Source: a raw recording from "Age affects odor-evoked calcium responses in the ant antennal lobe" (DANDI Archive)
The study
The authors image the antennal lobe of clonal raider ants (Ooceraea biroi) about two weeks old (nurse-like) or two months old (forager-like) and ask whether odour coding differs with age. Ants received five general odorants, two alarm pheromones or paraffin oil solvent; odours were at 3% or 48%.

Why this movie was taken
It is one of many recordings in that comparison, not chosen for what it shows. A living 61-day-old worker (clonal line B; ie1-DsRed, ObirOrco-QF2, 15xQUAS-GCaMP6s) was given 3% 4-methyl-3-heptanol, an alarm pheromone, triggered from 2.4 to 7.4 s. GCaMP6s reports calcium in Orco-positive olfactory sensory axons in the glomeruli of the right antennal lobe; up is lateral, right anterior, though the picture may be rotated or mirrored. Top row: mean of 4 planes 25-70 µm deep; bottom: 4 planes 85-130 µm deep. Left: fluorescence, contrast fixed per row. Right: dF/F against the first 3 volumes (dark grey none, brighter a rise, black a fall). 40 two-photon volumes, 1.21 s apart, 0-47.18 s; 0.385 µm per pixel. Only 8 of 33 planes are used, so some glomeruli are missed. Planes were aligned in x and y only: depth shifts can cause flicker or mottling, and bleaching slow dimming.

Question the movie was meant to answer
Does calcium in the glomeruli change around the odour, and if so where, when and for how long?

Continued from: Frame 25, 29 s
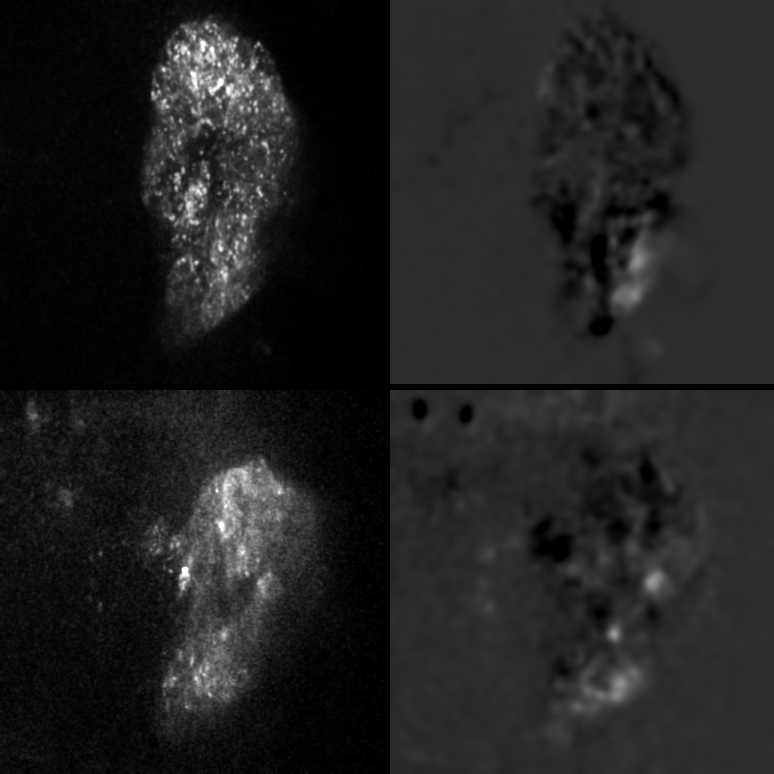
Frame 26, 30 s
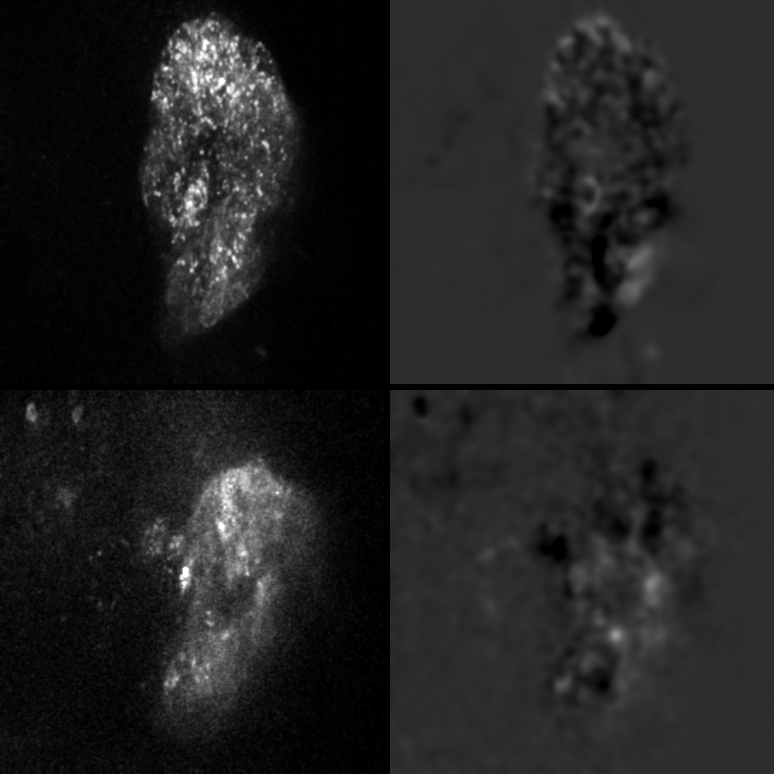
The axon terminals at the deep narrow end lose their brightening within one volume, about 23 s after the odour trigger ended, which supports the 29 s reading that they move in and out of the sampled depths. The patch that was brightest at 29 s falls from about 50% to 13%, and terminals a few micrometres away drop well below their starting level as raw fluorescence there dims to a few puncta. Calcium clearance alone should bring GCaMP6s back toward baseline, not so abruptly beneath it.

Other tissue moves at the same step. The two spots outside the lobe sharpen in raw fluorescence, though only one loses much of its darkness, and the small cluster partly recovers, so some tissue is nearer its starting depth. In the shallow planes, the ring of terminals near the centre reappears after fading at 29 s, consistent with one glomerulus cut again through its middle, while the narrow-end edge rise weakens.

The deep flank patch stretches and dims but stays about 30% above baseline through this reversal, unlike the narrow end. A small bright spot nearer the narrow end also persists, without a clear link to the odour.

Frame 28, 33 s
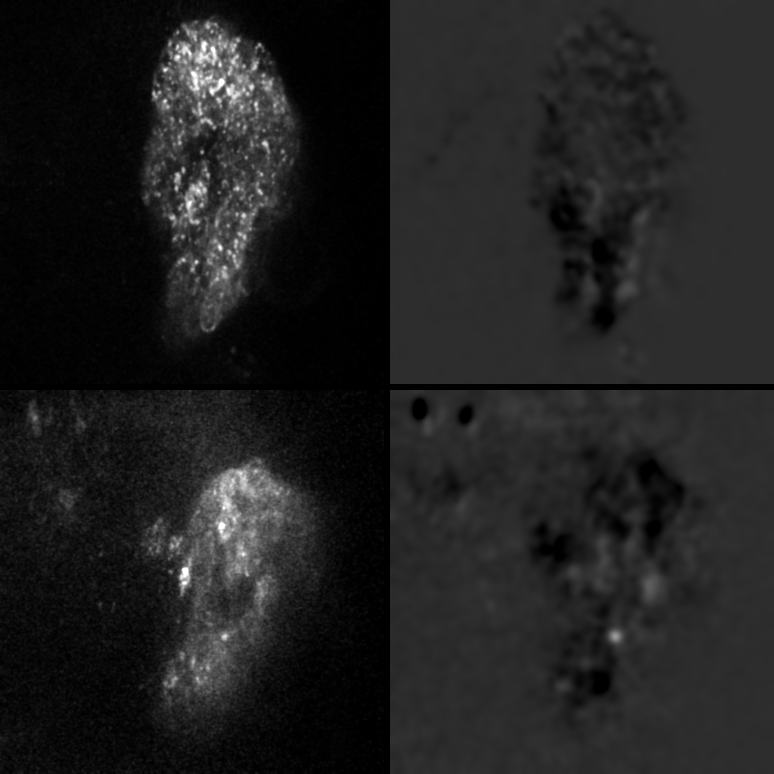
The lobe settles partly toward its starting position by 33 s, about 25 s after the odour trigger ended, and the long-lasting shallow rise at the narrow end largely goes with it. That rise holds at 31 s, then collapses within one volume to thin streaks as the bulging border draws inward in raw fluorescence. The mottling over the broad end fades and the loss on the adjoining side of the waist clears at the same step. This supports the 17 s reading that displaced axons, rather than late calcium entry, made the edge rise. The dark tip and opposite waist losses remain, so the return is incomplete.

Deeper tissue does not follow: both spots outside the lobe darken again and losses spread near the broad end, so the brain is probably tilting or deforming. The flank patch dims amid these changes, which cannot establish calcium clearance. The small bright spot persists where raw fluorescence shows a single punctum, probably a terminal newly in the sampled depths.

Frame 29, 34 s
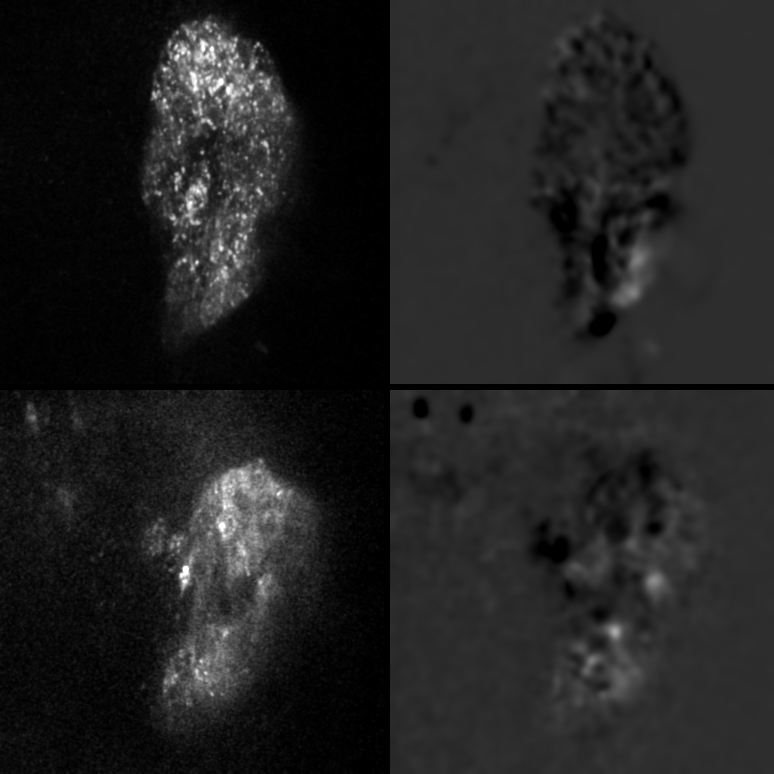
The lobe swings back out of its settled position about 27 s after the odour trigger ended, so the partial return at 33 s was brief. In the shallow planes, the narrow end's border again turns oblique and its outer side fills with labelled axons. The edge rise returns within one volume beside a compact dark tip, with new loss at the adjoining waist and coarser mottling over the broad end. This quick reversal further supports displaced axons over late calcium entry.

The deep narrow end brightens at the same step, its terminals forming curved streaks where a strong loss sat at 33 s, while losses near the broad end shrink. The flank patch also brightens, from about 16 to 34%, and becomes more compact, so tissue position sets part of its measured size. Position need not explain all of it, however: the patch remained raised at 33 s, when the edge rise had almost gone. Both spots outside the lobe and the small cluster stay dark, suggesting that the lobe is mainly tilting or deforming locally.

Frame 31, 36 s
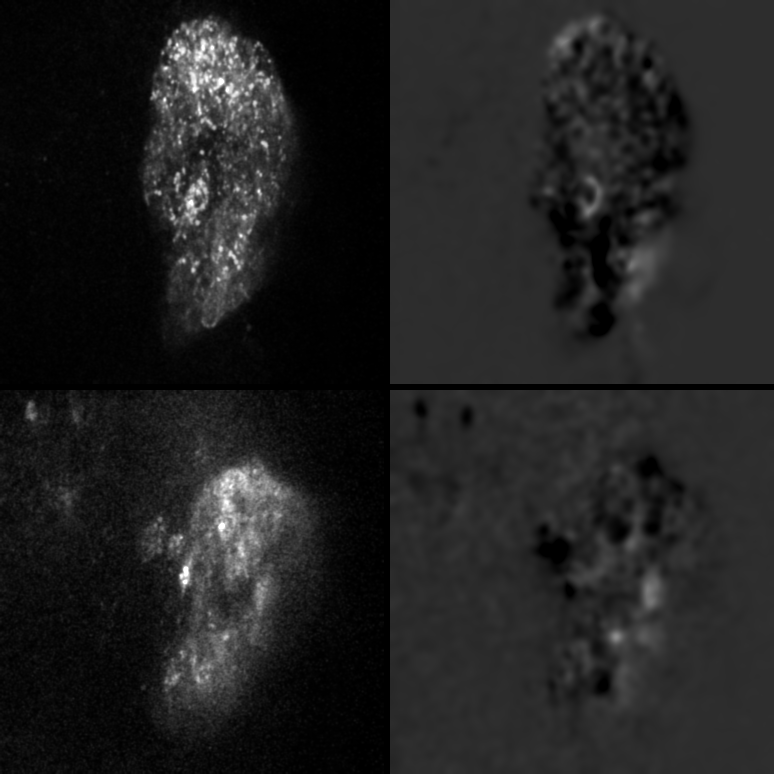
The lobe keeps tilting about 28 s after the odour trigger ended, and the deep narrow end's axon terminals lose the brightening they gained at 34 s. The rise shrinks at 35 s and by 36 s gives way to a compact loss and faint mottling, while raw fluorescence dims there. As this happens, the ring of shallow terminals near the centre reappears around a dark core and sharpens. It was also clear at 10 and 28 s, when the deep narrow end was bright, so the two regions are not locked together. One glomerulus cut again through its middle still explains the ring better than new firing.

Other shallow axons shift too: losses spread through the narrow end, its edge rise becomes fainter and more diffuse, and a bright rim returns at the broad end.

The deep flank patch spreads along its border at 35 s, then becomes an elongated streak, still about 24% above baseline. It does not fade with the narrow end, so the two are not tightly linked. Its changing shape points to a new section, which may overlie a lasting calcium rise. The small cluster stays dark.

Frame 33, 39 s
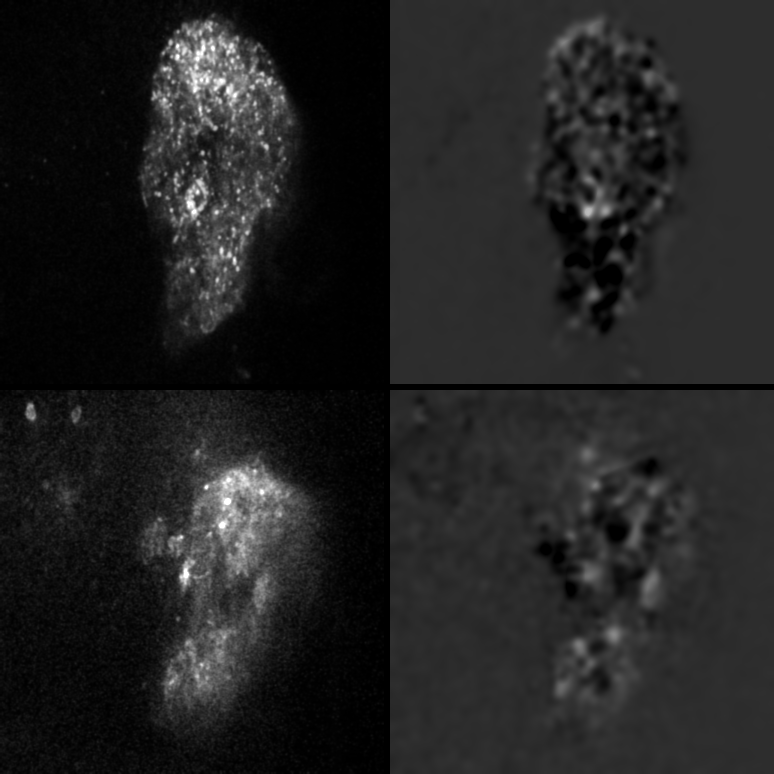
The lobe snaps partway back toward its starting outline about 31 s after the odour trigger ended, again erasing the shallow edge rise within one volume. That rise is still present at 38 s; by 39 s the border has drawn inward and the waist is notched, as at 33 s. The dark tip shrinks as well, and a paired gain and loss that relax together fit displaced axons better than late calcium entry.

Depth changes too. The spots outside the lobe lose most of their darkness at 38 s and are sharp in raw fluorescence by 39 s, when the small cluster partly recovers and new puncta appear beyond the broad end. The deep narrow end brightens in patches while losses fill the shallow narrow end, as tilting or sliding would produce.

The shallow ring persists through this deep brightening, as it did at 28 s, so its section and the narrow end's depth do not change as one rigid tilt. The flank patch dims during the shift, which cannot establish calcium clearance.

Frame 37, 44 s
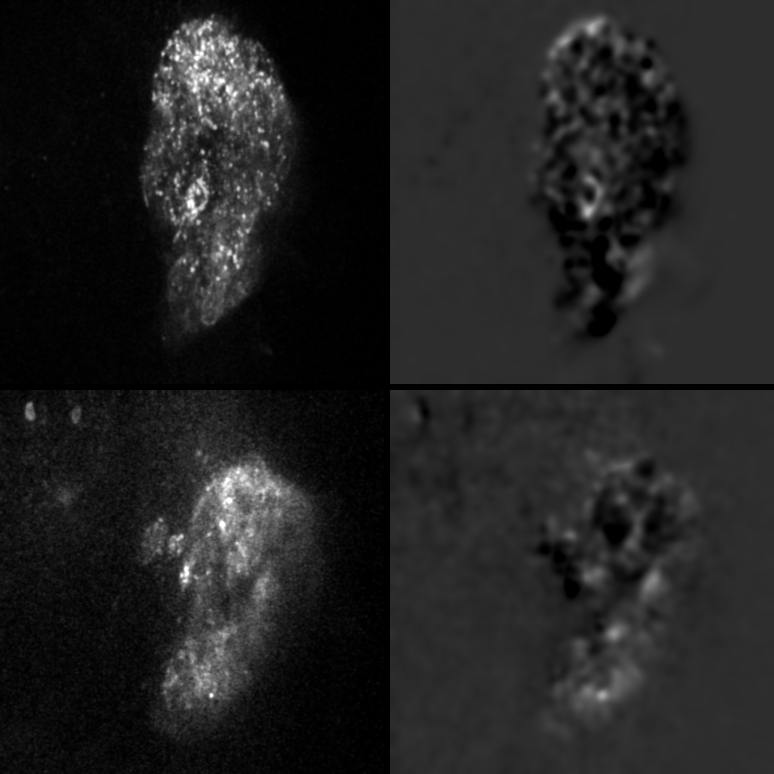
The lobe swings back out of its 39 s outline by 40 s, about 33 s after the odour trigger ended, so that partial return was brief too. In the shallow planes, the narrow end's border turns oblique again, and its dark tip and a faint edge rise return together. This repeats the 34 s reversal and again fits displaced axons. The broad end now carries one of the strongest shallow rises, a rim of terminals up to about 60% above baseline from 41 s, with coarse mottling across the lobe. The same rim brightened and vanished within single volumes at 12-13 and 28-29 s, so it too is probably displaced axons.

The deep narrow end loses its rise at 40 s and is patchily below baseline at 41 s. At 42 s it brightens again, but nearer the tip, and by 44 s forms a curved band. The flank patch also brightens at 42 s, with a faint band beside it. Their joint change fits a shared tilt acting on the patch's signal, though common or spontaneous firing is not excluded.

The shallow ring stays sharp throughout, with raised terminals around a dark core. A lasting change of section explains that core more readily than calcium entry. The small bright spot near the deep narrow end also holds steady, without a clear link to the odour.

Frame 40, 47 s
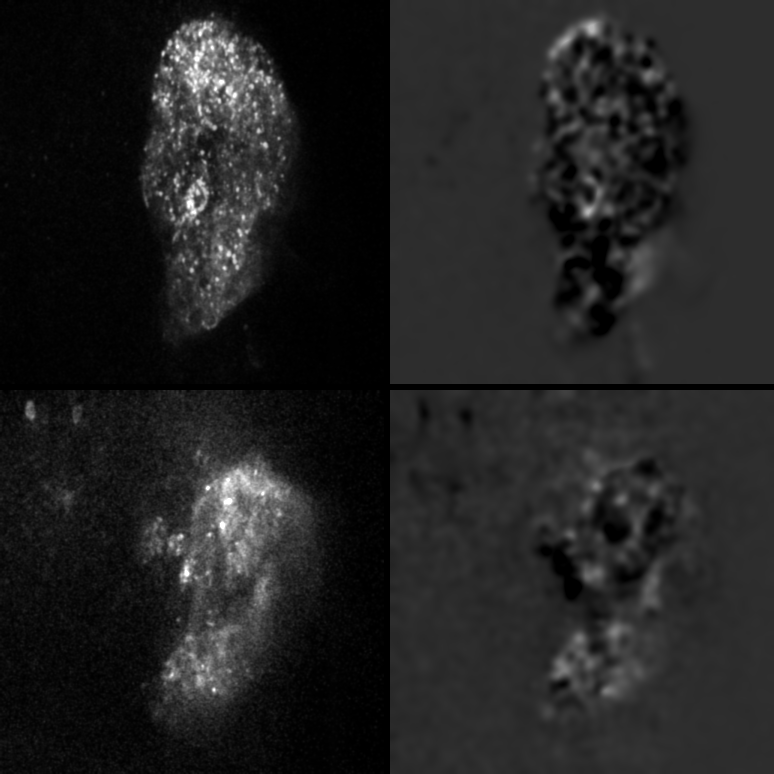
The lobe is still moving when the recording ends, about 40 s after the odour trigger stopped, and the flank patch remains the only credible odour-linked calcium rise. It stretches again into a streak and is down to about 17%, less than half its 22 s level but not back at baseline. Its onset soon after delivery, and rises at the same site in two other alarm-pheromone recordings of this ant, favour one active glomerulus. Movement still distorts its size and shape, so its decay cannot be timed.

The deep narrow end's curved band of raised signal becomes patchy at 45 s, gives way to a central loss at 46 s and returns as a speckled rise at 47 s, when sharper puncta appear in raw fluorescence. Such reversals between single volumes, with one of the outside spots losing and regaining its darkness in step, fit axons crossing the sampled depths better than GCaMP6s decay and renewed firing. The shallow ring keeps its dark core, and the broad end's bright rim persists, so the lobe has probably settled at a section different from its start.

Other weak or brief responses remain possible: the narrow end moved as the odour began, most planes are omitted, and this is one trial at the lower dose.

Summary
Olfactory sensory axons carry odour signals from the antenna into glomeruli, where calcium entry triggers transmitter release onto projection neurons and local interneurons. GCaMP6s reports only the Orco-positive axon terminals. Before the odour, these terminals changed little, although spots outside the lobe were already moving. In the first volume after the 2.4 s trigger, the lobe's narrow end shifted, and the lobe kept tilting or deforming until 47 s. One compact deep flank patch rose to about 30% at 8 s, reached about 46% at 22 s and fell unevenly to about 17% at 47 s, changing shape as it did. It is probably one odour-activated glomerulus. A rise along the shallow narrow-end edge strengthened at 16-17 s as the border bulged, then collapsed and returned with the border at 33-34 and 39-40 s, so displaced axons probably made it. Deep narrow-end terminals brightened repeatedly from 5 s, often reversing within one volume, and the broad end gained a bright rim late. Near the shallow centre, a ring of terminals appeared and vanished, probably one glomerulus cut at changing depths. The small deep cluster's darkening partly reversed, favouring displacement over suppression.

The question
The movie answers in part: one deep flank glomerulus probably responds, with moderate confidence. Its site rises about 17% at 5 s within a wider bright band, is low at 6-7 s, becomes a clear compact patch at 8 s and stays raised for about 39 s, as seen at 8, 13, 22 and 34 s. In another recording of this ant with the same odour, the same site jumps in the same volume; with 4-methyl-3-heptanone it rises from 5 s, and there the deep narrow end later dims while the patch stays up. A different ant given this odour shows a smaller flank rise. The decay here cannot be timed, because movement changes the patch's size. The edge rise follows its border, which argues against calcium there. Weak or unsampled responses remain possible, and one trial cannot address age.

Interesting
1. The narrow end shifted in the first volume after the trigger, and movement outlasted the odour by 40 s, yet tissue outside the lobe moved before it. This compound makes freely moving ants leave after initial attraction (PMC9941220), so the ant may have reacted to it, to airflow, or moved spontaneously. Confidence is low for a reaction. Filming the body during randomly timed pheromone, solvent and no-flow trials would separate these.

2. The shallow ring, clear at 10-12, 15, 28, 30 and 35-47 s, suggests that sensory axons end mainly in one glomerulus's rim, perhaps leaving its core to other neurites. Confidence is moderate for a changed section, lower for this wiring. A fine depth stack, then staining of sensory axons and projection neurons, would test it.

3. The deep flank patch outlasted the odour by tens of seconds. Lingering odour, prolonged firing or slow calcium clearance could sustain it, with depth shifts adding to its swings; I favour a real, motion-distorted response with moderate confidence, since repeated movement could repeat an artefact. Repeated 3%, 48% and solvent trials with all 33 planes, three-dimensional alignment and a calcium-insensitive marker in the same axons would decide.

